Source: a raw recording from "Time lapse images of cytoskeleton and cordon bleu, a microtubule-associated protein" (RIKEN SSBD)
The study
The authors ask how microtubules affect condensate formation and actin assembly by the actin nucleator Cobl (cordon-bleu) at epithelial junctions, using cell recordings and assays with purified proteins.

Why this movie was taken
It is a cell-free single-molecule TIRF recording made to count photobleaching steps per spot. Purified FLAG-EGFP-tagged full-length mouse Cobl, 5 nM, is on cleaned glass in 150 mM NaCl without crowding agent. No cells, actin or microtubules are present. Grey is EGFP, the only channel. A companion recording uses the D5 fragment (residues 1001-1337, the tandem WH2 domains). There are 200 frames, each a running mean of 3 made by the authors, so abrupt changes are smeared over neighbouring frames. The field is a 25 x 25 pixel crop enlarged 12x without interpolation, so each square block is one original pixel. Contrast is fixed and linear, and not comparable with other movies. Timing is uncertain: 0.102 s per frame (file header) or 0.5 s (archive). Scale is uncertain: 0.08 µm per original pixel (field 2 µm) here, but 0.16 µm in the companion's file. No clock or scale bar is mentioned.

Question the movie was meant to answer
How does the EGFP signal of each spot change over the recording, and in how many steps?

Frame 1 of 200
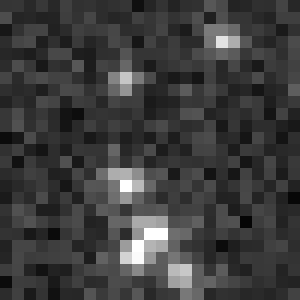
Single Cobl molecules, or small assemblies of them, sit on bare glass, each presumably carrying one EGFP. In cells, Cobl nucleates actin filaments: its C-terminal WH2 domains bind actin monomers and bring them together into a filament seed. Here actin and microtubules are absent, so the recording probes only whether Cobl associates with itself. TIRF excites EGFP close to the glass, so adsorbed protein stands out while freely diffusing protein adds mostly haze. Under illumination each EGFP eventually bleaches irreversibly in one abrupt drop, so the number of drops in a spot gives a minimum count of its Cobl molecules. Immature or already bleached EGFP would lower that count, blinking can mimic a step, and the 3-frame mean turns each drop into a short ramp.

At the start, about six spots still hold fluorescent Cobl. Four are separate and compact, as expected for objects smaller than the diffraction limit. The brightest signal is elongated with two maxima, so it is probably two neighbouring Cobl particles whose images overlap rather than one large assembly. The spots differ in brightness, which may reflect different Cobl numbers, but uneven illumination or height above the glass could do the same, and the brightest pixels appear clipped. One frame cannot give stoichiometry; the coming losses must.

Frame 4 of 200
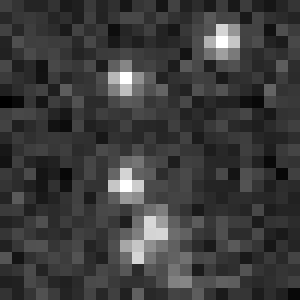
The Cobl particles begin to change their EGFP output, each in its own way. The lower member of the elongated pair loses about a third of its signal and the lowest particle nearly half, both staying in place, while the upper pair member dims only slightly. Bleaching of some of their EGFPs, blinking, or Cobl shifting away from the glass could each cause such partial losses, and averaging turns any abrupt change into a ramp, so I would not count steps yet.

The two particles farthest from the pair instead gain signal. The farthest brightens by more than half within two frames and stays brighter, and its nearer neighbour holds for a frame and then rises by about half by frame 4. Bleaching cannot add signal, so EGFP recovering from a dark state is plausible, as is a Cobl molecule landing or shifting closer to the glass. The isolated particle just above the pair holds steady, which, with gains and losses side by side, argues against a uniform change in illumination or focus.

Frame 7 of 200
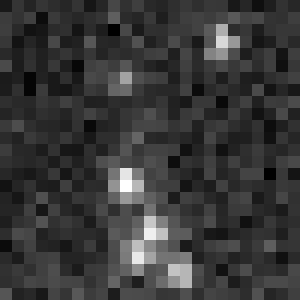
The nearer neighbour of the farthest Cobl particle loses about half of its EGFP signal. Its flanks weaken first while its clipped peak hides the decline, then the peak itself falls sharply, leaving a dimmer spot in place. One of several EGFPs going dark, or the unfinished ramp of a larger drop smeared by the 3-frame mean, would look like this; bleaching, a dark period and movement away from the glass cannot yet be told apart. The farthest particle dims by about a third over the same frames, undoing its early rise, as expected if that rise was a temporary fluctuation.

The lowest particle regains its signal within a frame or two and holds it, and the pair's upper member brightens slightly and then falls back. Bleached EGFP does not recover, so the lowest particle's earlier dimming was not bleaching: blinking, or motion relative to the glass, fits better, and such dips should not be counted as steps. The isolated particle above the pair stays bright, so these changes are local to each particle.

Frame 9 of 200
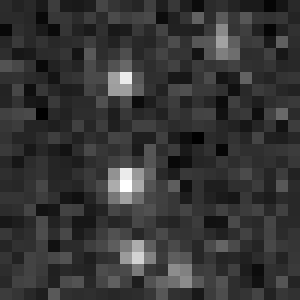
The upper Cobl particle of the pair loses all detectable EGFP, falling to about half its signal and then to background within two frames. A single abrupt loss spread by the 3-frame mean would look like this, so one active EGFP probably went dark; two losses in quick succession would merge into the same ramp. Its partner persists in place as a compact spot, only slightly dimmer, which supports the earlier reading of two separate particles. Bleaching is the simplest cause, but detachment or a long dark state remains possible until the site stays empty.

The neighbour of the farthest particle shows why that caution matters: it regains most of its signal at the same position, so its fall two frames earlier was not bleaching. Blinking fits better, although fresh Cobl binding there is possible. The farthest and lowest particles dim without disappearing, too ambiguously to count as steps. The isolated particle stays bright, arguing against a field-wide change.

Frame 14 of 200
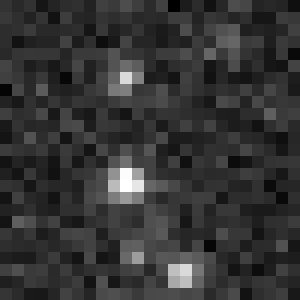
The surviving Cobl particle of the pair now loses about half of its EGFP signal, fading over about three frames, as one abrupt loss smeared by the running mean would. It does not go dark: after a low point at frame 12 it holds a dim but clear level at frames 13 and 14. One of two active EGFPs going dark would explain this lasting lower level, and so would a single EGFP that now blinks faster than the averaging, or Cobl sitting farther from the glass. Its former upper neighbour has not convincingly recovered, apart from a faint rise by frame 14, so bleaching, detachment and a long dark state all remain possible there.

The lowest particle does the reverse, climbing steadily in place until it is among the brightest. Bleaching cannot do this, so EGFPs are probably returning from dark states, or Cobl is settling closer to the glass or newly binding. The farthest particle fades to a weak remnant too gradually to give a clear step. Its neighbour stays lit, dimming only slightly at the end, and the isolated particle brightens a little with a clipped peak, so a field-wide loss of excitation is unlikely.

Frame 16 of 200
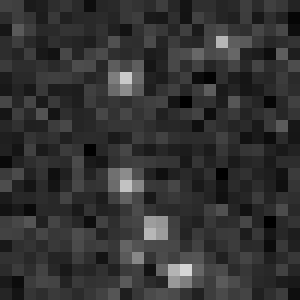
The upper Cobl particle of the former pair lights up again, rising over two frames to a compact spot where it had gone dark by frame 9. My earlier reading that its lasting darkness favoured bleaching or detachment is therefore weakened: the same EGFP has probably returned from a long dark state, although another Cobl molecule landing at that site would look alike. Either way, its earlier fall cannot yet be counted as a bleaching step. Its partner remains a faint, flickering remnant.

The isolated particle, steady until now, meanwhile loses much of its EGFP signal in place, its clipped peak and flanks falling over two frames. One or more EGFPs going dark would explain this, but the 3-frame mean may not have finished the ramp, so the remaining signal is not yet proof of a second fluorophore. Because the pair's upper member rises as this one falls, a field-wide loss of excitation is unlikely. The other particles change too little to count.

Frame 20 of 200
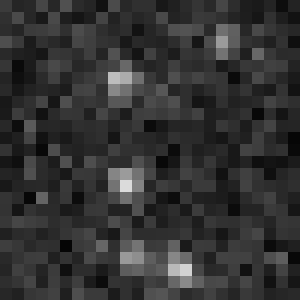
The isolated Cobl particle shows reversible blinking: its EGFP signal falls almost to background for about two frames, then returns at the same position by frame 20. What I treated at frame 16 as a possible second fluorophore was therefore probably the unfinished ramp of this dip, and the fall is not a bleaching step. One dominant EGFP entering and leaving a dark state fits best, though replacement by another Cobl molecule or motion relative to the glass could look similar.

The upper pair member does the opposite, going dark again after only a few lit frames. A brief return of its EGFP, or a short Cobl visit to the glass, would explain both changes. Its partner strengthens into a modest but persistent spot, so its earlier loss was not complete bleaching. The farthest particle brightens just as the isolated one darkens, then fades, again arguing against field-wide illumination changes. No permanent loss can yet be counted.

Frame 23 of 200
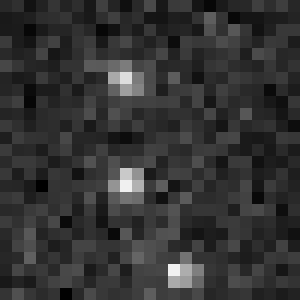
Two of the dimmer Cobl particles lose most of their remaining EGFP signal. The surviving pair member falls from a modest spot to a faint patch, mostly within one frame, and the farthest particle sinks almost to background over about two frames. For each, one active EGFP going dark, smeared by the 3-frame mean, would suffice. Bleaching is possible, but both sites have dimmed and recovered before, so another dark state is at least as likely, and neither counts as a final step until it stays dark.

The isolated particle meanwhile completes its recovery, reaching a near-clipped peak and holding it. This supports my reading that its earlier dip was reversible, probably blinking of its EGFP. The lowest particle dips slightly, then ends brighter, with its peak shifted by one pixel, which noise could explain as easily as movement of the Cobl. The farthest particle's neighbour stays lit, so these losses are local rather than a fall in excitation. The upper pair member remains dark.

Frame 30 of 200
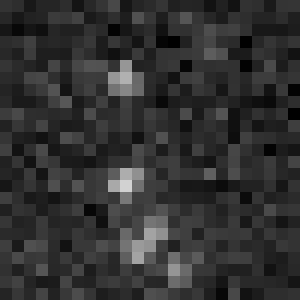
Both Cobl particles of the former pair regain EGFP signal at their old sites, at different times. The upper member returns first, as a compact spot by frame 25, and fades by frame 28 as the lower begins to rise; by frame 30 both are lit and touching. This supports two particles with independently switching EGFPs. One Cobl moving between the sites, smeared by the 3-frame mean, is a less likely alternative, and repeated binding from solution remains possible. The lower member's loss at frame 23 was therefore not a bleaching step.

The lowest particle instead dims over about six frames to a modest remnant. One abrupt loss would be smeared over only about three, so several EGFP losses, blinking or movement away from the glass would fit better. The isolated particle dips and partly recovers, its upper neighbour fluctuates and ends dimmer, and the farthest particle stays near background apart from a brief flicker. Still no loss can safely be counted.

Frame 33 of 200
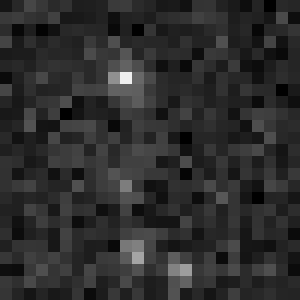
The isolated Cobl particle loses most of its EGFP signal again, after climbing to a near-clipped peak at frame 31 and then dropping steeply in the next frame to a weak remnant. One active EGFP going dark fits this smeared fall, but the site has dimmed and recovered before, so blinking is as likely as bleaching, and the remnant may be an unfinished ramp.

The upper pair member fades over the same two frames, while the lower member, almost touching it, stays lit. A shared drop in local excitation is therefore unlikely, and the near-simultaneous losses are probably coincidence. Because both members shone together for at least two frames before only the upper faded, one Cobl hopping between sites becomes less likely.

The isolated particle's upper neighbour gains a near-clipped peak, but its flanks weaken, so I would not infer another active EGFP. The lowest particle persists with a one-pixel peak shift, within noise, and the farthest stays near background.

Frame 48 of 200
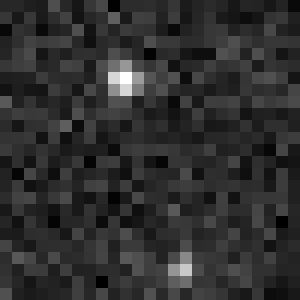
The lower pair member loses its EGFP signal after a long bright spell: apart from one dip at frame 40, to about a third of its peak, it stays lit through frame 46 and then falls to near background at its site by frame 48. One active EGFP going dark would suffice, but this site has recovered before, as it did again from that dip within a frame or two, so this is only a candidate bleaching step. The lowest Cobl particle nearby stays lit throughout, so the loss is local.

The isolated particle's remnant is gone one frame later, by frame 34, and the site then stays dark. Its whole fall therefore took about three frames, the length that averaging gives to one abrupt loss, so the remnant was the end of that ramp rather than a second fluorophore. This dark period already far outlasts its earlier blink, which favours bleaching or detachment without proving either. The upper pair member remains dark too.

The isolated particle's upper neighbour dims to about half around frame 42, then recovers strongly in peak and flanks by frame 48. This reversal fits EGFPs returning from dark states, Cobl settling closer to the glass, or new Cobl binding, but not bleaching.

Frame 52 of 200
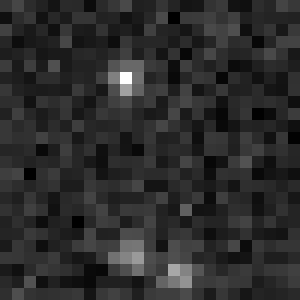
EGFP signal returns at or very near the lower pair member's site, which was near background at frame 48. A faint, off-centre rise at frame 51 becomes a broad, modest Cobl spot at frame 52. If this is the same particle, its earlier loss was another dark period, and my candidate bleaching step there should be withdrawn. A fresh Cobl molecule landing close by would look much the same, and the 3-frame mean may not have completed the rise, so neither its final brightness nor its exact position can yet decide.

The isolated particle's upper neighbour keeps a clipped peak while its flanks weaken gradually from frame 48. Some EGFP emission has probably been lost, but this gives no clean step. The lowest particle briefly brightens at frame 50, then dims with a small peak shift, within its usual flicker. The isolated particle's site remains dark, making bleaching or detachment somewhat more likely there.

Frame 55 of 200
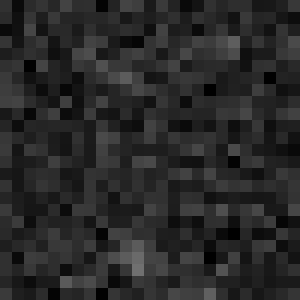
Two of the last three clearly lit Cobl particles lose nearly all their EGFP signal, at staggered times. The lowest particle goes first, dropping mostly within one frame and near background by frame 54. The isolated particle's upper neighbour, among the longest-lasting emitters so far, falls over about three frames to a weak trace at frame 55. The 3-frame mean would give such a ramp from one abrupt loss, so one EGFP going dark in each, or several almost together, could explain it. Neither particle had fallen this low before, which makes these better bleaching candidates than the earlier partial dips.

The third particle, at the lower pair member's site, behaves differently: its returned signal strengthens slightly at frame 53, then weakens to a little over half of that by frame 55 without going dark. Its rise while the lowest falls, and its survival while both others vanish, make a field-wide loss of focus or excitation unlikely, so the losses belong to the particles themselves. With recoveries so common here, I count the two as candidate bleaching steps only.

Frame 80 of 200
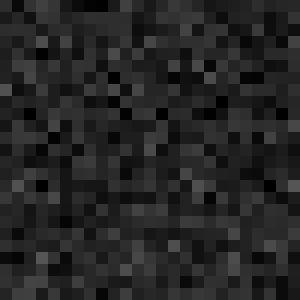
The Cobl site at the lower pair member's position, dim but still lit at frame 55, regains EGFP emission before fading. Its signal climbs from frame 56, is highest around frames 60 to 65, settles at about two thirds of its peak for frames 66 to 69, then halves within one frame at frame 70 and is near background by frame 72. Bleaching cannot produce the rise, so EGFP blinking or a new Cobl molecule landing fits better. The intermediate level before the final drop might reflect two fluorophores lost one after the other, but slower blinking or slight movement of Cobl could produce it too.

A weaker signal comes and goes at the farthest particle's site between about frames 59 and 69 and is doubtful by frame 76, so its EGFP probably returned for a while. The bright recovery shows that the darkness elsewhere was not simply lost focus or excitation; the isolated particle, its upper neighbour, the upper pair member and the lowest particle all stay dark. By frame 80 no Cobl particle stands clearly above background. Accumulated bleaching is probable, with detachment and dark states still possible, so the number of steps per particle remains unresolved.

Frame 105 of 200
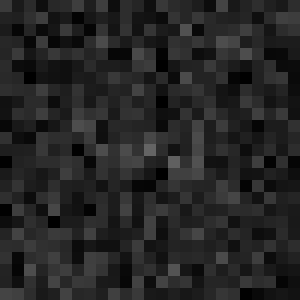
Two of the original Cobl sites begin to emit again, weakly and briefly, while the others stay dark. The farthest particle's site lights up from frame 87 and is strongest at frame 92; the lower pair member's site follows, strongest at frame 93. Each covers a few adjoining pixels, as a single small emitter would, at roughly a third of its brightness early in the recording. Both weaken by frame 97 and return faintly around frame 101; the lower pair member's site is lost by frame 105, when the farthest is doubtful. Because both signals sit at places where Cobl was seen from the start, EGFPs flickering out of dark states on held Cobl fit better than chance landings, though repeated binding at sticky patches is possible.

A still weaker signal also comes and goes near the centre from about frame 90, where no particle was clearly lit before, so it may be a newly landed Cobl or one whose EGFP had been dark.

The returns at two sites show that their EGFPs were not all bleached, or that Cobl rebinds there. At the other sites the lasting darkness makes bleaching or detachment more likely than at frame 80. These weak rises and falls add no countable step.

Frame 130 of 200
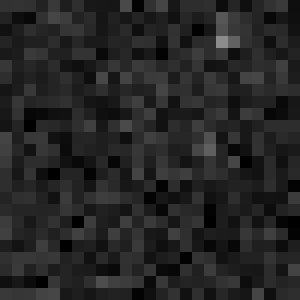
The farthest Cobl particle's site keeps giving EGFP emission, in weak bursts rather than a lasting recovery. It is lit through frames 106 to 113, strongest at frame 111, fades to a faint level around 117, returns at 120 to 124, weakens by 126 and brightens again at 130, spread over several adjoining pixels. Return to the same place as the original particle favours Cobl held on the glass with a blinking EGFP over random landings, though repeated binding at a sticky patch is possible. Bursts shorter than the 3-frame mean would be diluted, which may help explain their dimness.

The lower pair member's site flickers once more around frames 109 and 110 and is then lost in background. The weak signal near the centre recurs at frames 113 to 116 and 120 to 125 and then disappears. It spreads into adjoining pixels, so it behaves as a dim emitter rather than a noisy camera pixel, perhaps a late-landing Cobl that then bleached or left. The faint spot elsewhere at frame 130 needs to persist before it counts. The other Cobl sites remain dark, consistent with bleaching or detachment, and the reversible bursts add no countable step.

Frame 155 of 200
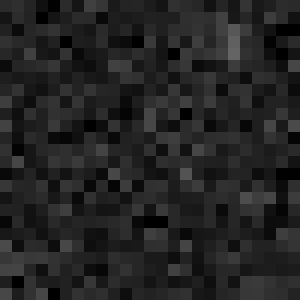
The farthest Cobl particle's site, the only one still emitting, keeps flickering, and the rest of the field stays dark. After a burst that peaks at frame 131, its EGFP signal falls to a doubtful trace by frame 134 and is lost in background around frames 138 to 144. It returns at 146 to 150 over several adjoining pixels, weakens at 151, then rises to its strongest burst since the early bright period at frames 152 to 154, reaching nearly half of its early maximum, before dropping to a modest level at 155. This further return after a longer dark gap strengthens the case for a Cobl particle held on the glass with a blinking EGFP, although repeated binding at a sticky patch remains possible. The height of the burst also suggests that the dimmer ones may be brief emissions diluted by averaging, rather than a permanently dimmer fluorophore. The signal's centre shifts by about a pixel between bursts, which noise at this brightness, slight movement of a tethered Cobl or separate landings could all produce.

The other faint spot at frame 130 does not persist, so it was a brief emission or noise, and the weak signal near the centre does not recur. The remaining original particles show no recovery, consistent with bleaching or detachment, and no countable step is added.

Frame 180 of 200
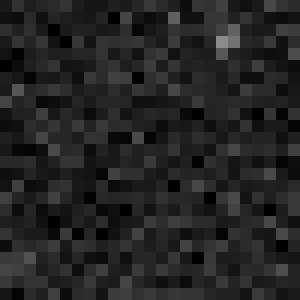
The farthest Cobl particle's site, the last still emitting, fluctuates through this interval, with shorter and shallower dim periods than before. Its EGFP signal is faint at frames 156 to 159, bright at 161 to 163, modest to about 168, weak again at 169 to 173, up at 175, almost gone at 177 and 178, and bright again at 180, matching the earlier rise and spreading over several adjoining pixels. At least one EGFP there has therefore escaped bleaching, or fresh Cobl keeps binding at the same spot. Weak signal during most of the dim periods suggests that they are not all true dark states: a dim emitter blinking faster than the 3-frame mean, or Cobl wavering in height above the glass, could sink towards noise at times.

The peak moves between neighbouring pixels, which makes a faulty camera pixel unlikely, but at this brightness noise could shift it as easily as a moving Cobl tether. The other original particles remain dark, consistent with bleaching or detachment. The rise at frame 180 cannot be a bleaching step, so this site still lacks a final drop to count.

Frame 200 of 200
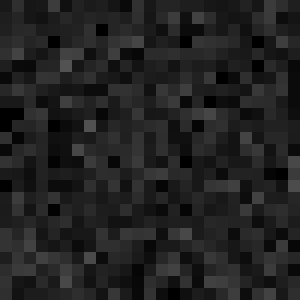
The farthest Cobl particle's site, the last to emit, ends the recording dark, but its EGFP never shows a clear final drop. After the frame 180 burst the signal falls to a faint trace around 183 to 185, sinks into background at 187, returns weakly at 190 and modestly at 191 to 193, and is undetectable from 195 to 200. This fits a blinking EGFP on a tethered Cobl, or repeated Cobl visits to one spot. The final dark stretch is no longer than earlier gaps, so bleaching cannot be claimed.

The other original Cobl sites stay dark, as expected after bleaching or detachment. Over the whole recording, four particles ended their bright life in a single fall to background without return: the isolated particle and the upper pair member near frame 32, the lowest particle and the isolated particle's upper neighbour near frames 53 to 56. One dominant active EGFP in each is plausible. The lower pair member and the farthest particle instead spent long periods at dimmer levels, which could mean a second fluorophore, fast blinking or movement. This favours few Cobl molecules per spot over large assemblies, but clipped peaks, averaging, recoveries and dark EGFPs prevent a secure count; unaveraged intensity traces from many spots would be needed.

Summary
Cobl helps cells start actin filaments; here, without actin or microtubules, only its presence on the glass and any self-association could show. Purified Cobl carries EGFP, which TIRF detects near the surface until bleaching silences it. About six particles were lit at frame 1, two of them overlapping. From frame 4 (0.3 or 1.5 s, depending on frame interval) to frame 55 (5.5 or 27 s) they dimmed and recovered at different times, so their EGFPs behaved independently and bleaching alone cannot explain the traces. The isolated particle and the upper pair member went dark for good near frame 32; the lowest particle and the isolated particle's upper neighbour followed near frames 53 to 56. The lower pair member outlasted them, peaked again around frame 63 (6.3 or 31 s) and fell at frame 70 (7 or 35 s). None stood out clearly at frame 80 (8 or 40 s). Later its site flickered weakly until about frame 110, and the farthest particle's site gave recurrent bursts, last seen around frame 193; nothing was detectable at frame 200 (20 or 100 s). Bleaching probably dominated the lasting loss, but detachment and dark states remain possible.

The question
Partly. Four of six particles, after reversible fluctuations, ended in one fall to background, about as long as the 3-frame mean makes of an abrupt loss, and did not return. The isolated particle dipped and recovered (frames 14–20), then fell from frame 31 and was dark by 34; the upper pair member, after two earlier returns, fell for good at 32–33; the lowest fell at 53–55 and the isolated particle's upper neighbour at 53–56. One dominant active EGFP in each is plausible. The other two gave no clean count: the lower pair member had dimmer levels between bright ones, including one just before its drop at frame 70, and the farthest faded gradually to a weak, flickering state. In the companion D5 recording most spots also ended in one fall to background, while one switched repeatedly first. Clipping, averaging and dark EGFPs prevent a secure Cobl count.

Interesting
Emission returned after dark gaps at the same sites (frames 16, 20, 25, 52). EGFP blinking on held Cobl is likely, since GFP can go dark reversibly (PMC4169462), while rebinding from solution could look similar; confidence is moderate. Washing out free Cobl and comparing with covalently immobilised EGFP would separate them.

The last emitter sits at the farthest particle's original position, to well within the size of its spot, so it is probably that Cobl or its binding site. It was mostly much dimmer than at first, but a burst at frame 153 reached nearly half its early maximum, which suits blinking faster than the averaging or movement on a flexible tether. The place match is fairly secure, the cause not. A separate weak spot near the centre appeared only from about frames 90 to 125, perhaps a late-landing Cobl. Unaveraged fast imaging, with a second dye marking Cobl's position, would test both.

The background between particles fell by about a quarter by frame 55 and more slowly afterwards. The D5 background also fell. The isolated particle's upper neighbour was as bright near frame 48 as at the start, so falling excitation is unlikely to be the main cause; diffuse Cobl bleaching or being lost from the illuminated layer is plausible, and a camera offset drift could contribute. Buffer-only fields and a pause in illumination to see whether background recovers would help.

